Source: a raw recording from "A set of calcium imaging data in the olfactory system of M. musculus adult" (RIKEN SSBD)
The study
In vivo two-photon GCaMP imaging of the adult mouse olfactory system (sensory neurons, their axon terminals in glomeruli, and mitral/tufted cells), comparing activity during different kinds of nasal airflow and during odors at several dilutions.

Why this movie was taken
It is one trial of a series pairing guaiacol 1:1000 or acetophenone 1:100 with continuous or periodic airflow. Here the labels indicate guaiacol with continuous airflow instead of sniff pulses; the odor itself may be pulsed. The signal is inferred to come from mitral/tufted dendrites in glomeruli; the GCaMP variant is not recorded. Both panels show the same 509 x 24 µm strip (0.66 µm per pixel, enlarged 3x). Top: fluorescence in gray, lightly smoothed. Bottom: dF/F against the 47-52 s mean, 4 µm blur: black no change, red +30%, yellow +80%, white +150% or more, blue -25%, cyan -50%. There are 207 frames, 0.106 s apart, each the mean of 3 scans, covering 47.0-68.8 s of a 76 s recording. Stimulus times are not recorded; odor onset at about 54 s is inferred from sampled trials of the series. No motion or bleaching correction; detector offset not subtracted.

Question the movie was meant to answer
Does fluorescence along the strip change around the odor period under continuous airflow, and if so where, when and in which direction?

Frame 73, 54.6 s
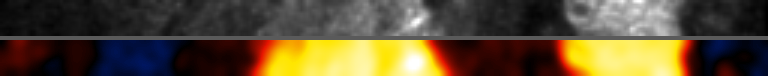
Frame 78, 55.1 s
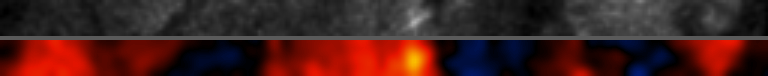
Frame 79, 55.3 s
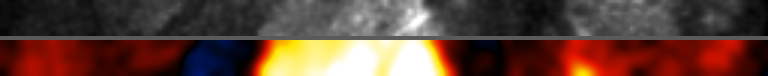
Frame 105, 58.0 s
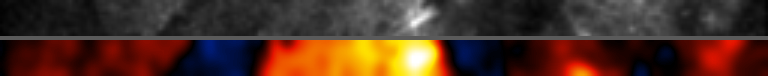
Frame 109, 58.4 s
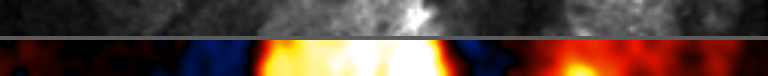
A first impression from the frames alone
The densest glomerulus acquires its lag at the second pulse instead of starting with it. Frames: both territories switch on in the same 0.1 s frame at 54.6 s. At 55.3 s mid-strip exceeds +100% while the densest glomerulus is only near +15%, and it trails by about one frame in later cycles (58.2-58.4, 59.4-59.5, 60.0-60.1 s). Inference: a fixed difference in odor arrival or receptor latency should already appear in the first burst, so this argues against the simple later-input explanation in the notes. A delay built within 0.6 s fits adapted sensory axons crossing threshold later, or inhibition left by the first burst. A late rise starting from a suppressed level can also look like a lag. Caveat: with 0.106 s frames, a smaller lag in the first burst would be missed.

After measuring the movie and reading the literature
A glomerulus falls behind from the second odor pulse
In three guaiacol recordings from a mouse's olfactory bulb, one glomerulus responds almost together with a neighboring territory on the first odor pulse, but on all 27 later pulses measured it responds 0.04-0.13 second later, for a reason these movies cannot settle.

First, what could not be tested: the cause. There is no receptor-axon imaging, no GABA block, no change of pulse interval and no access to the 35 ms scans, and two mechanisms fit almost equally well.

What is seen: two territories of the olfactory bulb respond to guaiacol about every 0.6 s. The right-hand, densest glomerulus lags the middle territory more on every later pulse than on pulse 1, in 27 of 27 pulses over 3 of 3 guaiacol trials. In the main trial the lag is -0.001 s at pulse 1, 0.069 s at pulse 2 and 0.096 s on average over pulses 2-10. The second continuous trial goes from -0.006 to 0.040 s and then about 0.095 s. In the periodic-airflow trial pulse 1 already lags by 0.036 s, then 0.128 s, so the 'starts together' part holds in 2 of 3.

Three-scan averaging could not have produced it: simulated zero lag reads as zero, and a constant 0.1 s lag would have shown at pulse 1, although a constant lag of about 0.03 s might be missed. Motion is under half a pixel. Light from an adjacent rim that lags at every pulse is about 10% or less of the signal. A fixed odor-arrival delay of 0.1 s is therefore excluded, as the first reader argued.

Adapted sensory input is my first choice by a small margin (about 0.40). The burst weakens at the pulse where it becomes late, and fresh acetophenone bursts in the same glomerulus lead by 0.016-0.057 s in 3 of 3 trials. Evidence against: among pulses 2-10 amplitude does not predict lag (n=27, rho -0.30, p=0.13), and two trials with different amplitudes have equal lags.

Inhibition left by the previous pulse is close behind (about 0.35). A first, narrow simulation seemed to reject it, but a scan of 200 settings found 8 that match the continuous trials, all with suppression peaking at the next onset. None reaches the later fall of the periodic trial (0.124 s). A switch from early to late dendrites within the glomerulus is third (about 0.15): unneeded for pulse 1 in 2 of 3 trials, ambiguous in the third.

The nearest paper opened, PMC4672005, reports that adaptation delays sharp mitral/tufted responses by 15-24 ms by sniff seven. What remains new is the size, its appearance after one pulse, and the contrast with a nearly stable neighbor, in one glomerulus of one strip. The probable source paper (Iwata et al. 2017) could not be read.

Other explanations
(a) Delayed inhibition or refractoriness left by the previous pulse (about 0.35). My first, narrow simulation gave at most about 0.03 s of lag; a wider scan OVERTURNED that: 8 of 200 settings, with suppression peaking 0.60-0.65 s after the previous pulse, that is at the next onset, give 0.08-0.125 s on the rise and 0.05-0.09 s on the fall, matching the two continuous trials (0.10 and 0.065). Also for: undershoot to -48% after the last pulse, back to about -20% within 0.6 s in trial 54. Against: needs such tuned timing; none of the matches reaches the periodic trial's 0.124 s fall. (b) Switch from early (tufted-like) to late (mitral-like) dendrites in the same glomerulus (about 0.15): pulse-1 fits need almost no late component in 2 of 3 trials (0.00-0.13 over five decay constants), but 0.91-1.41 in the periodic one, with poor fit. (c) Tonic threshold on unchanged input (about 0.03): no rise lag and earlier fall in the settings tried. (d) Fixed later odor arrival of about 0.1 s (under 0.02): excluded by pulse 1; a fixed part of up to about 0.03 s is possible, and trial 55 shows 0.036. (e) Averaging, motion, display or light from the fixed-lag rim (about 0.02): bias 0.003 s; shifts under 0.5 px; acetophenone rim 38-44 units with only 8-9 inside, so bleed-through is about 10% or less. The remainder is unassigned.

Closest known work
Nearest, PMC4672005 (Sirotin et al. 2015, eNeuro; opened): in awake mice, adaptation from first to seventh sniff lowers mitral/tufted responses and delays excitatory ones (sharp responses by a median 15.3 ms by cross-correlation, 23.9 ms directly), as dilution does; it cites about 50 ms for a 10-fold dilution in anesthetized animals. Same: repeated sampling gives weaker, later output. Left as new: near-full size (0.04-0.13 s) after one pulse, in one glomerulus against a nearly stable neighbor. PMC8059884 (opened in passages): successive inhalations change glutamate drive to mitral/tufted cells, with decorrelation already in the second 387 ms bin; passages read concern amplitude. PMC8578712 (opened in passages): adaptation and first-inhalation latency of glutamate drive under receptor blockers. PMC6597857 (opened in passages): inhalation-linked latency diversity. PMC6397952 (opened in passages): concentration-change responses across sniffs. PMC4585128 (opened in passages): habituation after 30 s of odor attributed to reduced peripheral input. PMC7485133 (opened in passages): tufted early, mitral late, though not reliably under artificial inhalation. PMC7378796 (opened in passages): sniff-locking by GCaMP. PMC3610170 and PMC6306510: opened in passages, no pulse-1 to pulse-2 lag found. PMC12236928 (opened): none of the words searched occurred.

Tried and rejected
Averaging, falling baseline and shrinking bursts: too small. Motion: under 0.5 px. Mid getting earlier: mid moves later too. Rim bleed-through: about 10% or less. Same-cycle inhibition and tonic threshold: wrong sign or no rise lag. WITHDRAWN: my claim that residual inhibition gives at most 0.03 s (reversed by), and an amplitude-latency rule across pulses (not significant). Pulse 11 of trial 55 dropped (dense amplitude 0.08). In trial 52 pulses 2-3 gave no measurable dense rise. Not possible here: unaveraged 35 ms scans, stimulus record, more animals or glomeruli, axon imaging, GABA block, changed pulse interval.

